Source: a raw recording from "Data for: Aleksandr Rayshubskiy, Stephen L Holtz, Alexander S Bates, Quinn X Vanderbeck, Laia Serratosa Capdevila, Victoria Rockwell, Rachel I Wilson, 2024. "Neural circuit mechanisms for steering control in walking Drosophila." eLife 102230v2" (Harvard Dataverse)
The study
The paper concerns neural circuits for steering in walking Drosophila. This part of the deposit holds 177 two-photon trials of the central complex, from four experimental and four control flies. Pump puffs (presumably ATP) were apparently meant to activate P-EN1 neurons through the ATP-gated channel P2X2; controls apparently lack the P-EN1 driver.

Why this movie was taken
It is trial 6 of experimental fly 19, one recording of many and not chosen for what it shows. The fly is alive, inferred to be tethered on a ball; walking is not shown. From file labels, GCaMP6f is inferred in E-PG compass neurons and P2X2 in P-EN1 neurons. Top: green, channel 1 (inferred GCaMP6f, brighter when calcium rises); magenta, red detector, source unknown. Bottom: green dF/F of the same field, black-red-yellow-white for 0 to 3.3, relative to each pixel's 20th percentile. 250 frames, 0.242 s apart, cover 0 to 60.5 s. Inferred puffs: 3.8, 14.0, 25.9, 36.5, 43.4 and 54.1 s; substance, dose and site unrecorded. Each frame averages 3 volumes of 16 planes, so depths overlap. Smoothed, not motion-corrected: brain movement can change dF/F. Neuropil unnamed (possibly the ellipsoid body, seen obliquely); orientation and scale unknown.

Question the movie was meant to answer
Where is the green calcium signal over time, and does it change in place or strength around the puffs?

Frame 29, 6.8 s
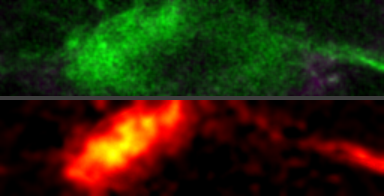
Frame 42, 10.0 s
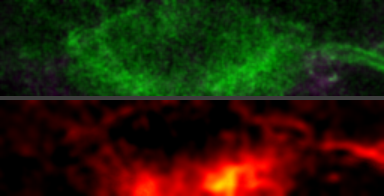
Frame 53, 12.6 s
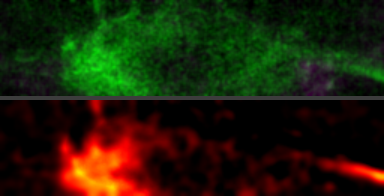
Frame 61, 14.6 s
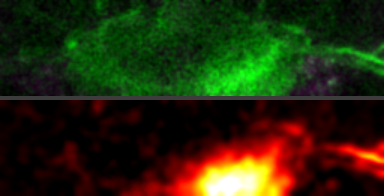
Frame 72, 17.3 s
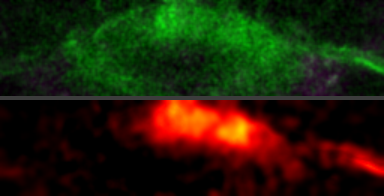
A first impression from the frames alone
The bump comes back to the far flank after five of six puffs, by two different routes. The bump re-establishes itself on the far flank after puffs 1 to 5: by about 5.6, 19.4, 28.2, 41.5 and 50.1 s. After puffs 1 and 3 it returns within roughly 2 s without visibly crossing the upper arc. After puffs 2, 4 and 5 it takes about 5-7 s and goes over the arc. It had also been on the lower far flank before puffs 2 to 6. A preferred sector with recovery from displacement is what a fly steering back to a goal heading would produce, and in that reading the two routes would be compensatory turns in opposite directions. An intrinsic attractor bias or uneven indicator expression could also favour this flank, and the sixth puff shows no clear return by 60.5 s.

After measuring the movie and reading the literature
Fly compass returns after a forced jump
After five of six puffs that threw the fly's compass signal to one side of its ring, the signal later reappeared on the other side, as the source paper already describes for this experiment, but in this movie it did so no more often than at randomly chosen moments.

What cannot be tested comes first: walking is not shown, so no return can be tied to a turn, and the one no-puff trial opened was unreadable. What could be tested came out against the reader's goal argument. The bump came back to its own pre-puff position within 7 s after 3 of 6 puffs here and 10 of 16 over four experimental movies from two flies; random start times give 4.67 and 11.63.

The fly's compass is a ring of E-PG neurons with one bump of activity standing for heading. Each of six puffs threw the bump to the same low, near sector. In the reader's loose sense it then reappeared on the far flank after five of six: through the bottom after puffs 1 and 3, over the top after 2, 4 and 5. Corrections: puff 1 does not regain its faint starting place; puff 4 is mostly upper far; the fifth return is at 48.9 s and the bump is leaving by 50.1 s; only puffs 4 and 5 give an arc route tracked without fading.

Could processing have produced this? Brain movement is at most 3 pixels and brightness is steady, so the jump and reappearance are not motion. But the lower ring is cut by the field edge, depths are averaged and angles are oblique, so the bottom route and the exact jump sizes are uncertain. The far-flank start is partly imposed: puffs were hand-timed to maximise the jump, which tended to land in one place.

The two routes do not by themselves show corrective turns in opposite directions, since all six jumps here have the same sign. Larger jumps seemed to go the long way round, but one route label changed on rescoring and only two long routes from a far-flank start were clean. Continued rotation, ordinary wandering and goal steering all remain possible. A standing goal would also raise far-flank visits at all times, so the failed specificity test does not exclude it.

The nearest known work is the source paper, which I opened. It describes the jump, the compensatory turn and the return in 40% of trials, both return directions, and controls in which 35% of chance jumps also returned. The jump repeats in the three other readable experimental movies; none of ten puffs in the control movie gave a scorable jump.

Verdict: a partly confirmed observation of a published effect. Goal steering contributes with about 55% likelihood, resting on the paper, not on this movie.

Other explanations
1. Ordinary wandering plus experimenter-chosen puff times (about 40% as the sole account here). For: random-start nulls are matched or exceeded; puffs were hand-timed to maximise the jump, and the bump tended to land in the same place, so a far-flank start is partly imposed; controls returned after 35% of chance jumps against 40% in experimental flies. Spontaneous large excursions returned in 2 of 5, too few to compare. Against: a standing goal would also raise visits at all times, so the null does not exclude one.
2. Continued rotation in the jump's direction (about 20% as a contributor). For: the jump goes far to bottom to near (frames 108-111) and the arc routes carry on that way, +201 to +216 deg. Against: 6 of 13 scored returns from a far-flank start in four movies reverse.
3. Route set by jump size (shortest path). In the revised scoring the over-arc returns followed larger jumps (seven far-start events, 106-171 deg, against six reverse, 75-124). The printed p of 0.008 includes an eighth event that began elsewhere (246 deg), so it is not relied on. Only two far-start arc routes were tracked without fading (141, 142). First scoring: p 0.022-0.035, but 0.18 for one ring centre, with one event (trial 7, 43.1 s) that changes class when rescored. Not established.
4. Intrinsic bias or uneven expression (about 10%). For: baseline is relatively high on the far flank. Against: z-scored phase agrees; same fly's trial 24 has far occupancy 0.21.
5. Brain motion or photometric artefact of the jump and return (under 3%): shifts 3 px or less.

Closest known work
Nearest, opened: PMC12279373, the source paper. Same manipulation and same jump-and-return in both directions, with ball rotation and DNa02 recordings; differs in selecting and pooling trials. Nothing is left as new beyond a single-trial description.
Green et al. 2019, Nature Neuroscience: not found in PMC searches, not opened, known here only through its citation in PMC12279373.
PMC10881397 (opened): compensatory turn after a 180 deg jump of the visual environment; perturbs the cue, not the bump.
PMC10881393 (opened): goal signal and E-PG bump during virtual rotations; no P-EN1 puffs in the passages read.
PMC5440168 (search abstract only): angular-velocity input to the compass.

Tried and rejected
Own-position return above random starts: not found (10 of 16 against 11.63). Far-flank return above random starts: not found in any experimental movie. Spontaneous low-near visits in the main movie: 3 of 4 led to the far flank in 1-2 s, as after puffs 1 and 3. Spontaneous large excursions: 2 of 5 returned, too few. Route against jump size: withdrawn as a claim, because one route label flipped on rescoring, most arc routes fade partway, and one ring centre removes the association. Drift as cause: 3 px or less. Uneven expression: z-scoring leaves phase nearly unchanged. fly19 trial 11: unusable. Second control movie: not opened, the five-movie limit was spent. The first map run printed main-movie values only and saved no other movie; redone in a check.

